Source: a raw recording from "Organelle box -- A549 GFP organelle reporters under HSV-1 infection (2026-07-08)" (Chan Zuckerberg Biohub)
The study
Live A549 human lung adenocarcinoma cells, each well carrying one GFP-tagged organelle marker, are left uninfected or infected with mCherry-tagged herpes simplex virus 1 at MOI 3 and imaged every 3 h on a spinning-disk confocal.

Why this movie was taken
It is one of 14 uninfected control fields (wells A5 and D5) for this marker, collected for comparison with 21 infected fields. Nobody chose it for what it shows. Top left: GFP-tagged ATP1B3, a plasma membrane marker, as a maximum projection that may not span the cells' whole depth. Top right: label-free phase, one plane. Bottom left: the virus's mCherry channel, one plane; it would fill infected cells, but this is an uninfected control. Bottom right: Hoechst (DNA), one plane. Seven frames, at 0, 3, 6, 9, 12, 15 and 18 h after virus was added to the infected wells; 0.351 µm per pixel. Fluorescence is shown with gamma 0.7 at fixed contrast and the brightest parts can saturate. Bleaching, drift and focus are uncorrected. Cells can move, divide or detach unseen between frames, and fields of one well may overlap.

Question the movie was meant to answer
Without virus, what do the cells, their ATP1B3 signal and their nuclei do over 18 h, if anything?

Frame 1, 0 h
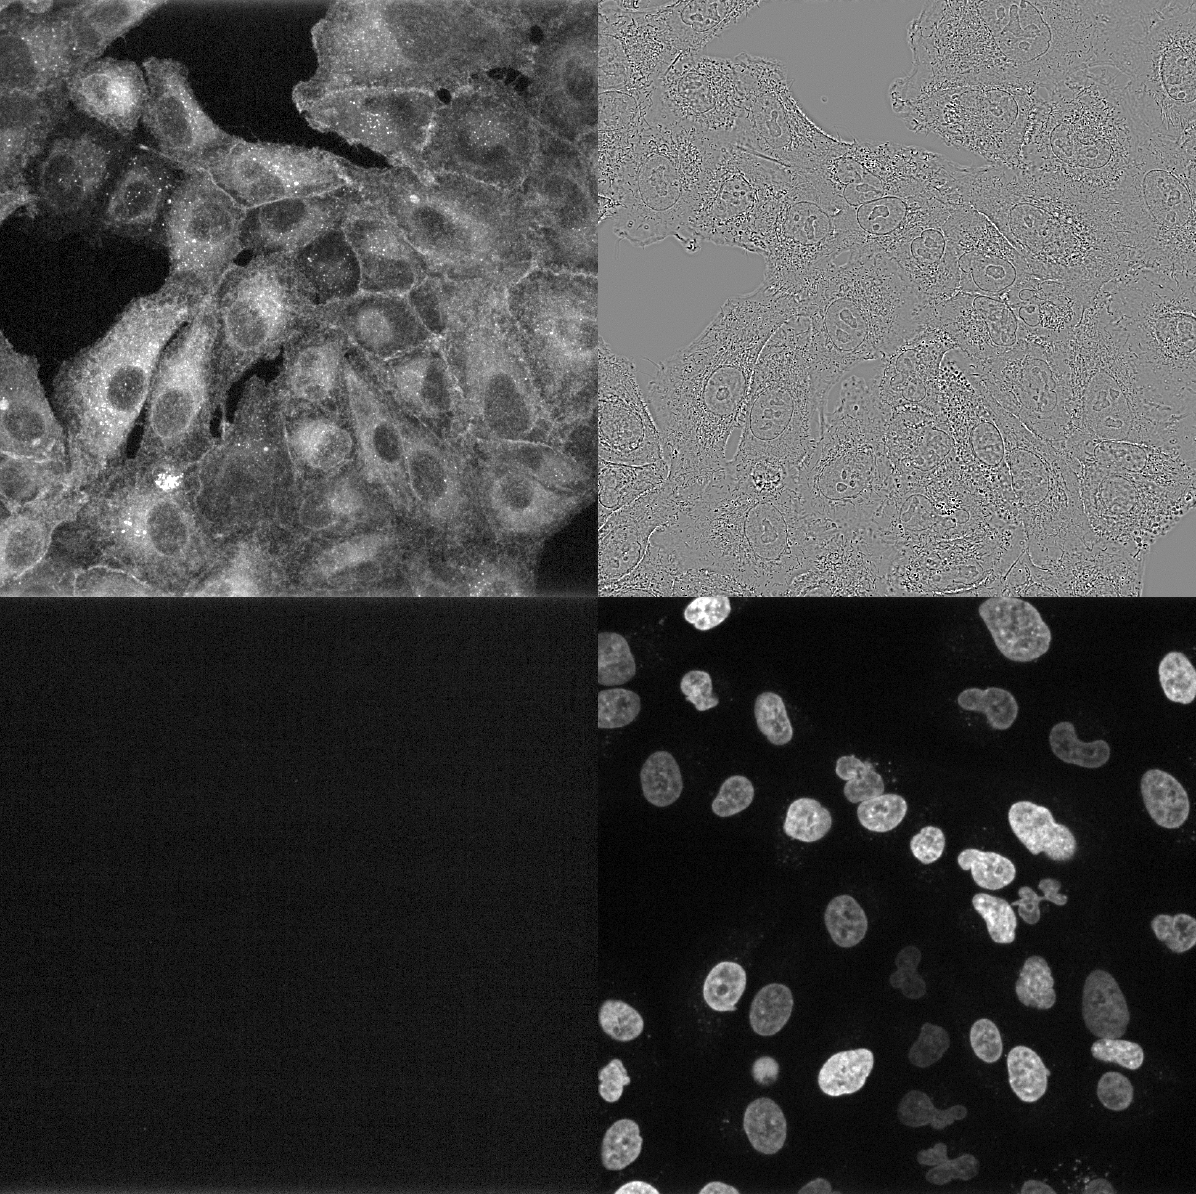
These are A549 cells, a line derived from human lung adenocarcinoma that grows as an adherent epithelial sheet. Each carries GFP-tagged ATP1B3, the β3 subunit of the Na⁺/K⁺-ATPase. From other work, β subunits pair with the catalytic α subunit in the ER and are needed for the pump to reach the surface, where it exports three Na⁺ for every two K⁺ imported, sustaining ion gradients and cell volume. The tag therefore reports where the subunit is, not pump activity. This uninfected well asks how membrane, nuclei and sheet change without HSV-1.

At the start the cells form a nearly continuous but subconfluent sheet, with bare substrate still open to spreading. ATP1B3 lines many cell–cell contacts and ruffled free edges; puncta and perinuclear signal are probably secretory or endosomal pools, although the projection also stacks upper and lower membranes over the cell body. Expression varies between neighbours. Most nuclei are oval, with textured chromatin and nucleoli visible in phase, but several are lobed or deeply constricted, so irregular nuclei exist here without virus. No clear mitotic figure is visible. One small, smooth, round DNA body coincides with intense ATP1B3 and granular phase material, probably a dying cell or its remnant. The mCherry channel is blank, as expected.

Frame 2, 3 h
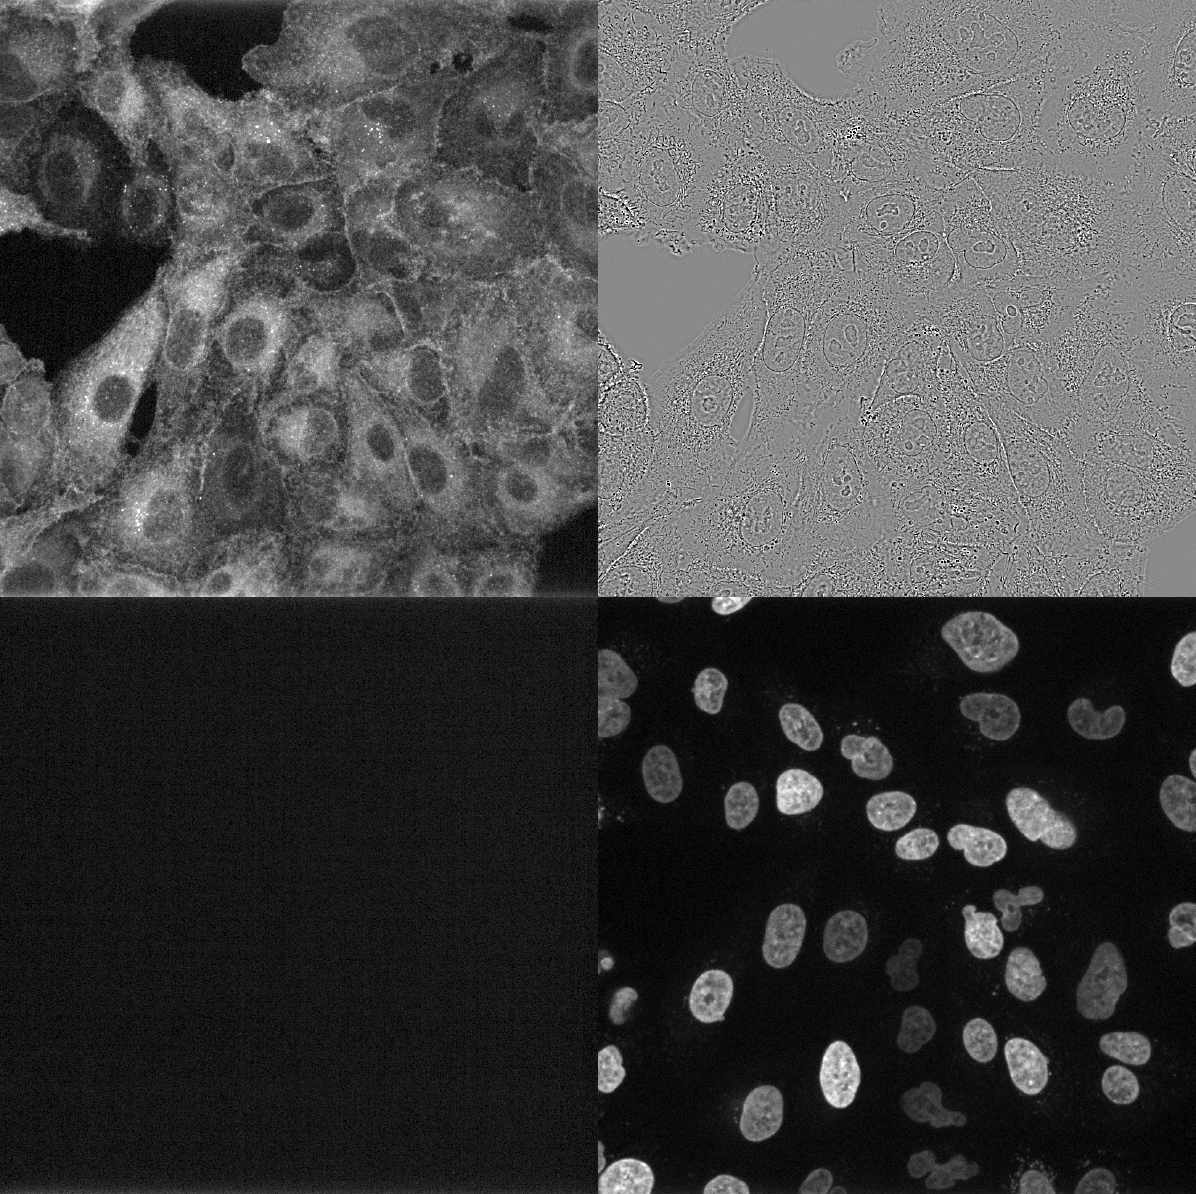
The sheet is closing its gaps, mainly by cells spreading and migrating. At the upper opening a broad cell has advanced its ruffled, ATP1B3-positive margin into bare substrate, its nucleus moving the same way, while cells opposite have extended too, so the opening has lost over half its area. Actin-driven protrusion at edges free of neighbours is the probable motor. The larger left gap narrows by only about an eighth. Of the narrow slits between cells inside the sheet, one has sealed, but another beside a bright-ATP1B3 cell has widened as its neighbour moved away, so closure is not uniform. Cell–cell borders shift as cells slide past one another, but ATP1B3 still marks contacts, edges and puncta, with no clear net redistribution.

The nuclei reorient and change outline with their cells. The horseshoe nucleus broadens, while deeply lobed ones keep their lobes, so irregular outlines can last at least 3 h in interphase. No mitotic figure is caught, though a whole mitosis could fit between frames. The small round DNA body and its intense ATP1B3 are gone, consistent with a detached or engulfed remnant. A crescent nucleus with a small round DNA body nearby has appeared at the left margin; its fate is unclear.

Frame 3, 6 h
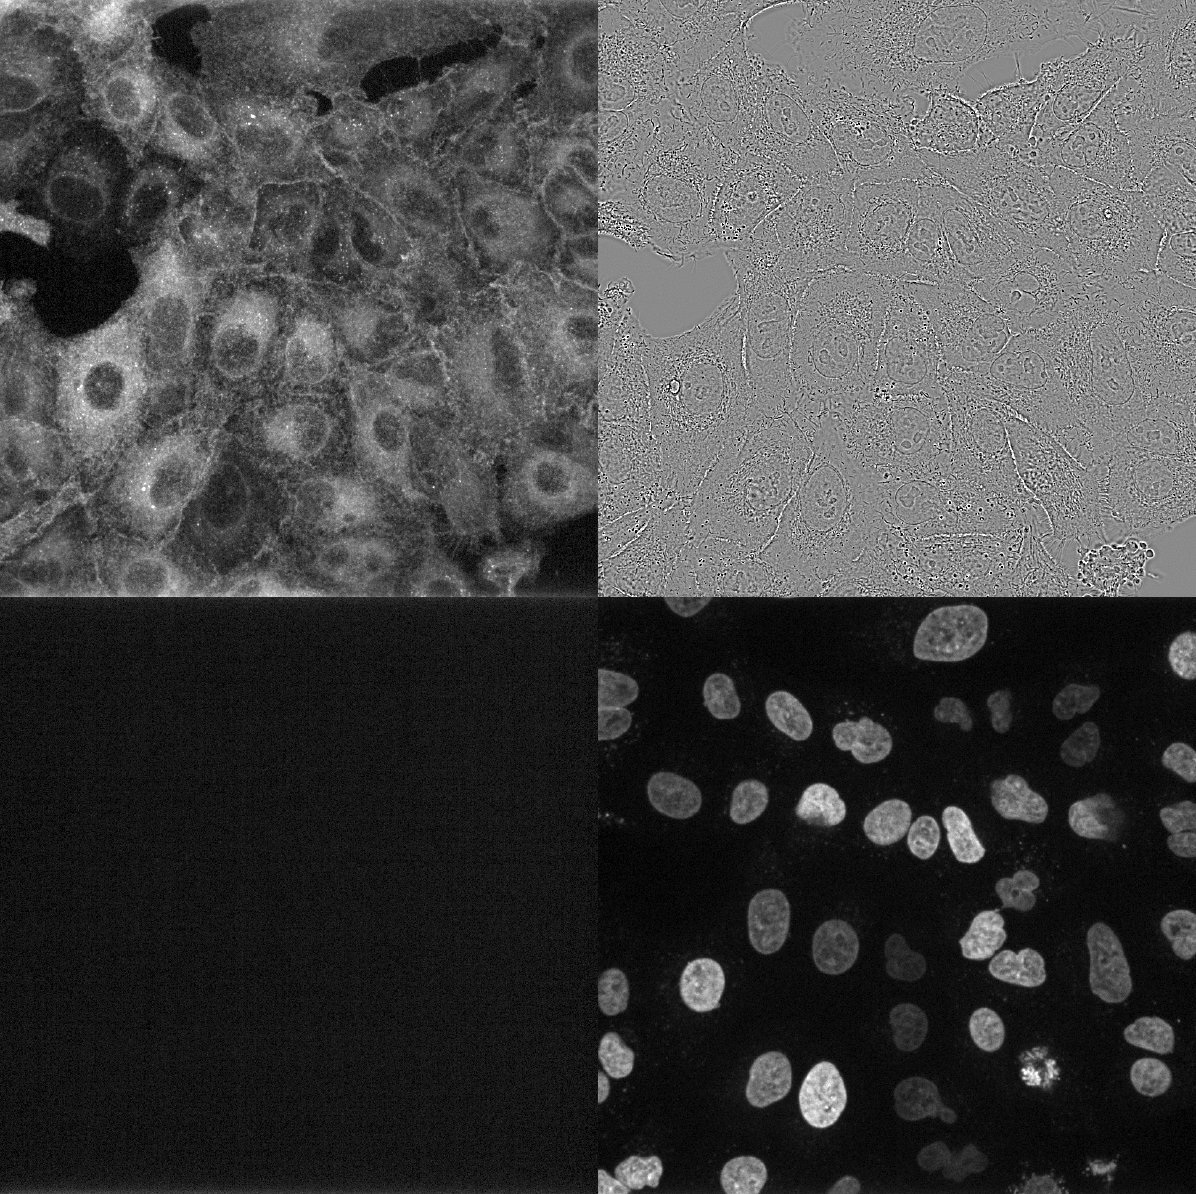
Cells in this control are now visibly dividing. In one cell near the lower-right gap, an oval interphase nucleus has become a ring of bright, separate chromosomes. This is prometaphase, when the nuclear envelope has broken down and spindle microtubules are capturing chromosomes, and ATP1B3 no longer outlines a dark nucleus there. A rounded, blebbed neighbour at the gap edge holds a compact bar of DNA, probably a metaphase plate, though early death could look similar.

Higher in the sheet, the horseshoe and a kidney-shaped nucleus have each been replaced by a pair of smaller nuclei, the horseshoe's pair each holding roughly half its DNA signal. These are probably daughters of divisions completed unseen, so an irregular outline did not stop either nucleus dividing. A long, constricted bright nucleus has also given way to two separate ones, by division or by overlapping nuclei moving apart.

Migration keeps closing the original gaps: the left one has shrunk by about a third and the upper opening to a remnant. But a new slit, crossed by thin strands, has opened along the broad upper cell's contact with the cells now holding the daughter pairs. These probably pulled away as they rounded for mitosis, leaving retraction fibres; in other work, rounding follows loss of focal adhesions at mitotic entry (PMC9106588). At the left margin, the small DNA body is gone.

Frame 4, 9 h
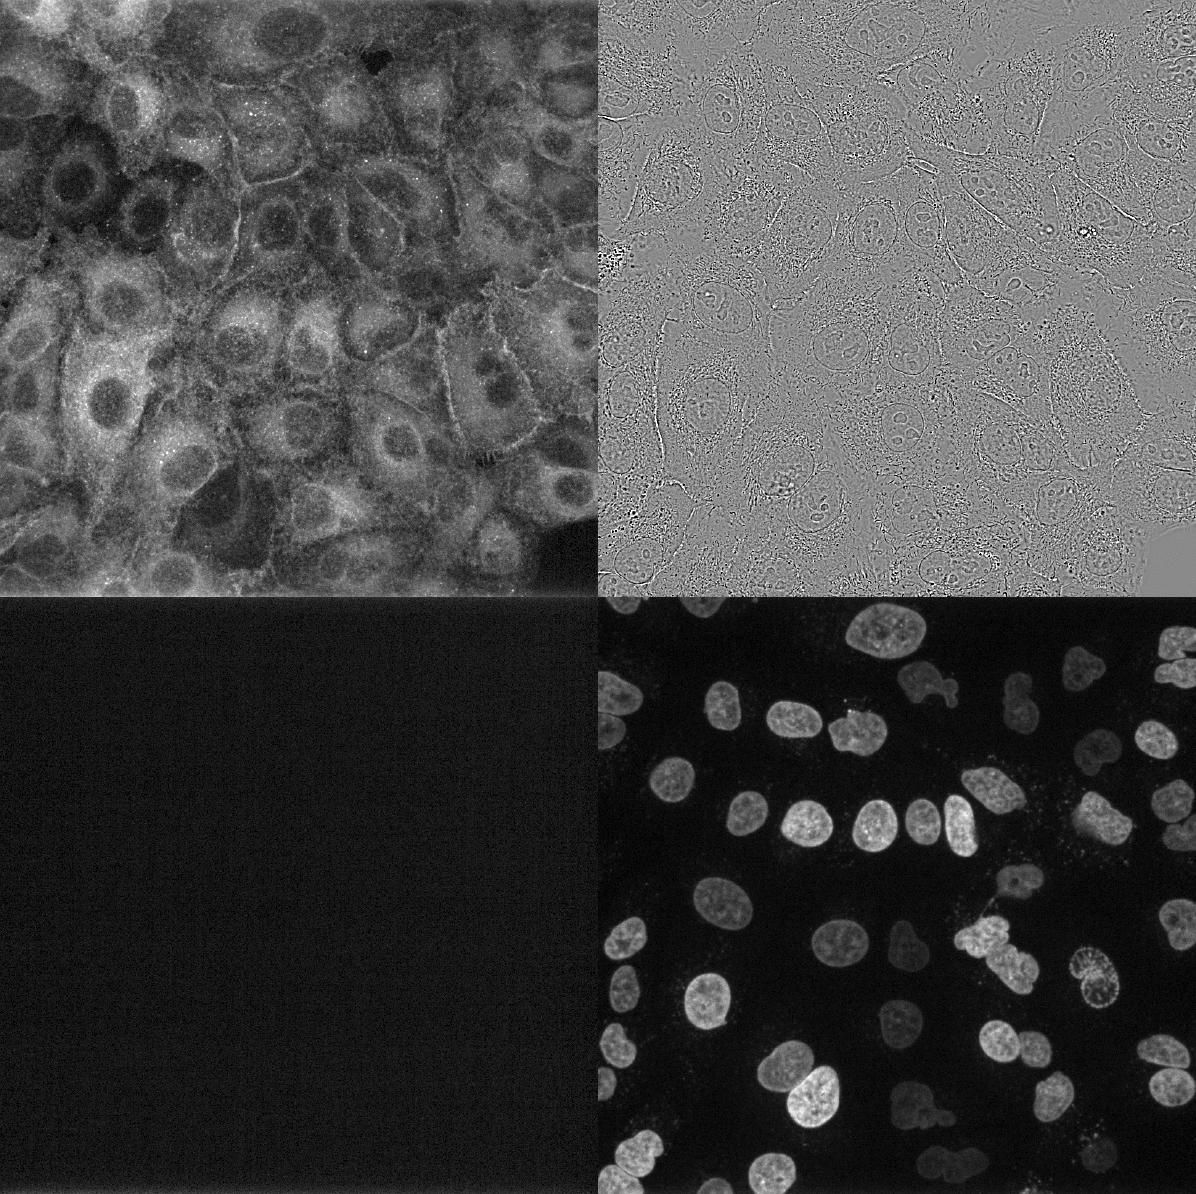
Cell division and spreading are together filling the sheet. Where the prometaphase cell stood at 6 h, two smaller interphase nuclei now lie, probably its daughters after chromosome segregation and envelope re-formation. The blebbed cell at the gap edge has flattened around a dim nucleus, so it was probably in mitosis rather than dying, though I cannot identify its sister.

Just above, an elongated nucleus now has a deep cleft and condensed clumps lining its rim. This is probably prophase: ATP1B3 is still excluded, suggesting an intact envelope, while the bright, spiky border may mark early retraction. Early apoptosis is less likely but possible.

The dim daughter pairs have moved apart, yet several are lobed. Elsewhere, a thin, beaded DNA strand runs from a lobed nucleus toward a much brighter neighbour. These two have lain side by side since 0 h, almost touching, and neither has visibly divided, so the strand is not a bridge from a division seen here; it could be an older tether drawn out as the nuclei separate, or extranuclear DNA puncta in a row.

Migrating cells, one carrying its nucleus leftward, have covered the left gap. The slit that opened along the upper contact has resealed to a pinhole as the daughter cells respread. ATP1B3 keeps its distribution.

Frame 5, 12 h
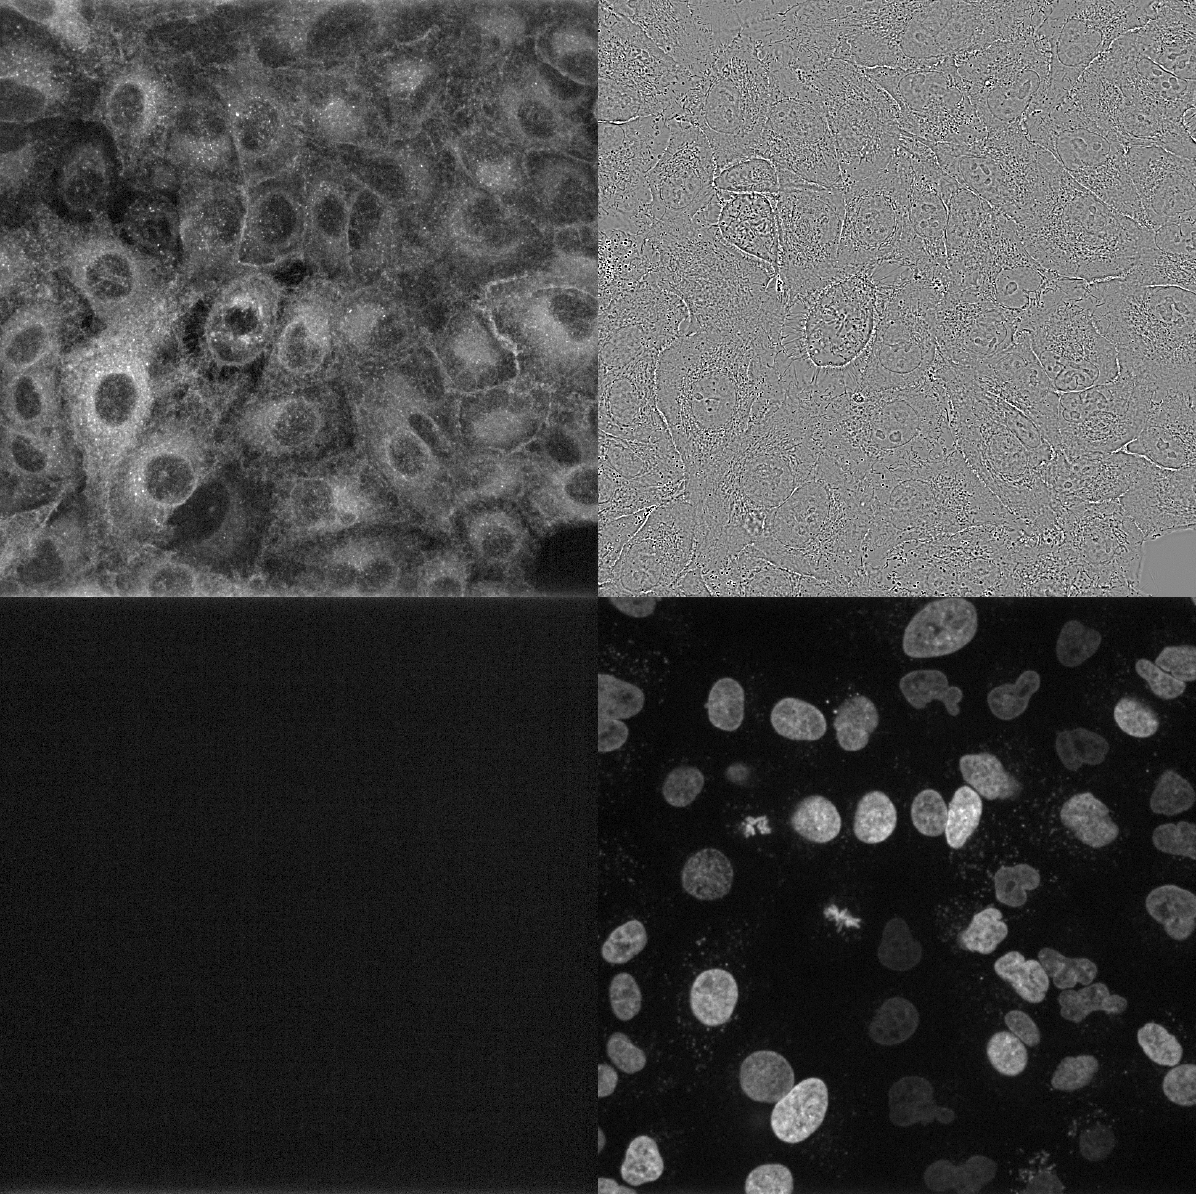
The sheet keeps dividing now that it is almost closed. Near its centre, an oval nucleus has become a compact, spiky chromosome array in a rounded cell, probably at late prometaphase or metaphase. ATP1B3 rings this cell's surface and also gathers inside it in bright clusters on two opposite sides of the chromosomes. These may be endosomes or other secretory membranes near the spindle poles; in other work RAB5 endosomes associate with the poles and spindle in mitosis (PMC6163544). Radiating fibres, probably retraction fibres, link the cell to its surroundings across small openings left as it rounded. A dimmer-GFP cell nearby has also rounded, with a small cluster of condensed chromosomes. A blurred DNA body in the adjoining dome may be its sister set out of focus, or belong to another rounded cell. Between them, a nucleus has rounded and its chromatin has turned thread-like, probably prophase.

The cleft nucleus of 9 h has been replaced by two lobed nuclei, with ATP1B3 apparently lining a new contact between them. This supports prophase over apoptosis. Since the parent nucleus was unlobed at 6 h, lobing can arise around mitosis, perhaps as the envelope re-forms. The DNA strand is no longer visible. The upper pinhole has sealed, but the lower-right gap remains, hardly changed in area since 0 h.

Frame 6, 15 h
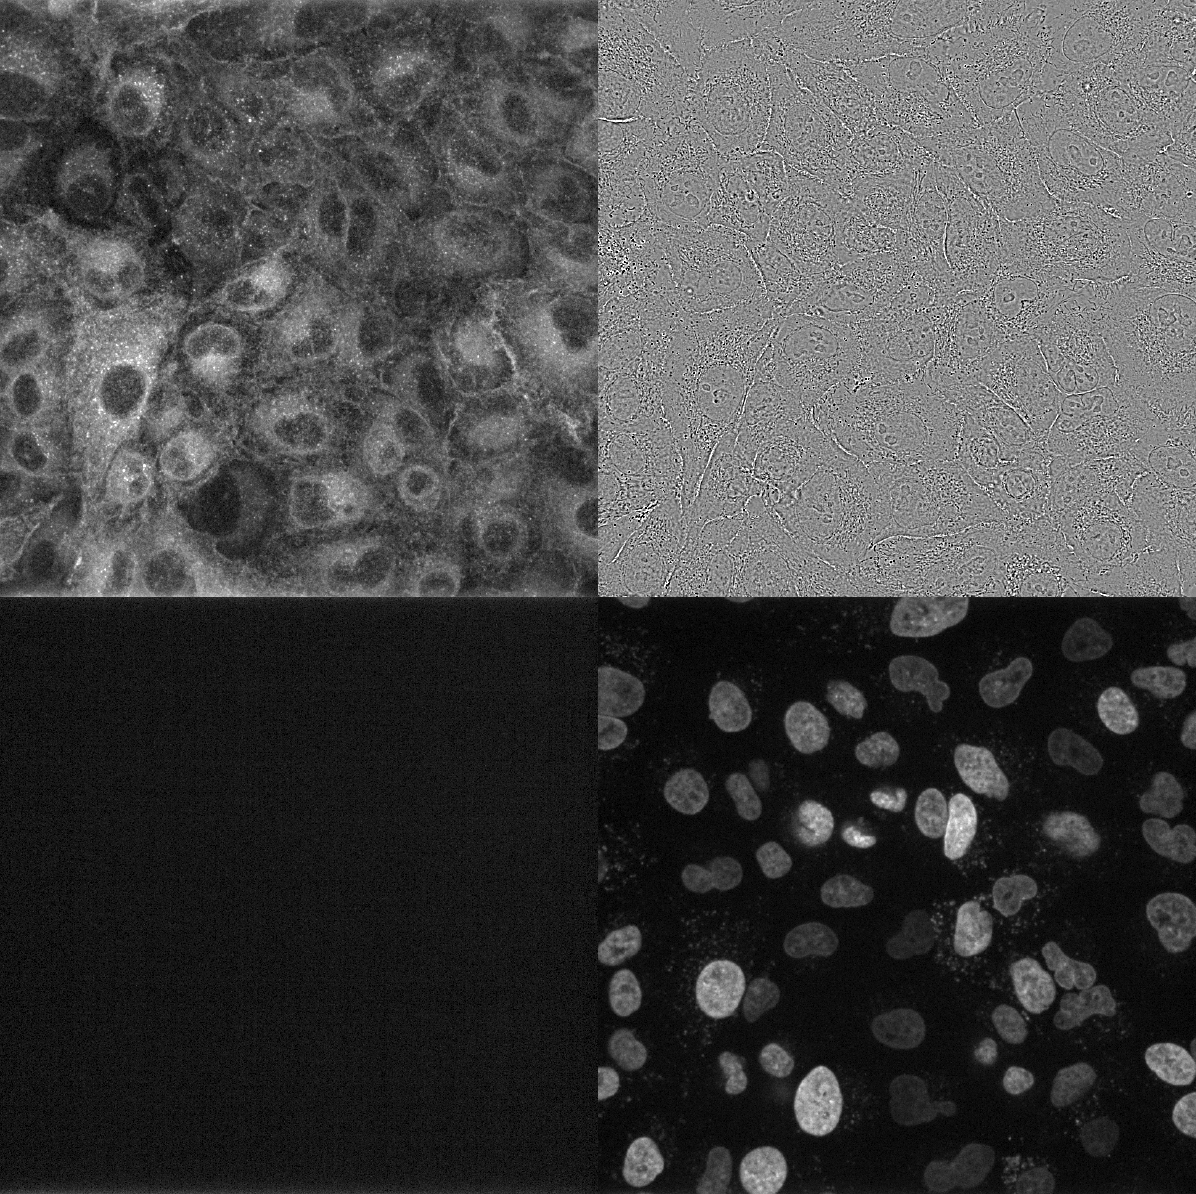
A cluster of divisions has finished and the sheet is now more crowded with small cells; visible nuclei jump by about a third in this interval. Where the central cell held its compact chromosome array at 12 h, two bright-ATP1B3 cells each carry a smooth interphase nucleus, so it probably segregated and re-formed its envelopes. In each, an ATP1B3 pool sits beside the nucleus, roughly away from the sister, possibly a reassembling Golgi or endosomal cluster near the centrosome.

Several single nuclei of 12 h have likewise become pairs of smaller ones, two pairs in compact, rounded cells toward the bottom of the sheet. Near the centre, one pair is still dense and curved, indicating late telophase or very early G1. Where the dimmer-GFP cell held its chromosome cluster beside a blurred body, three nuclei now lie, two crisp and one faint; the faint one may come from a separate cell, though a multipolar division is possible. The suspected prophase nucleus is now a two-lobed outline. No ATP1B3-lined border runs between the lobes and they share one juxtanuclear pool, so this may be one lobed nucleus or a binucleate cell, and prophase stays unproven.

The lobed pair lower right keeps its shape, so lobing can persist. Cells have covered the remaining corner gap, while ATP1B3 still marks contacts and puncta.

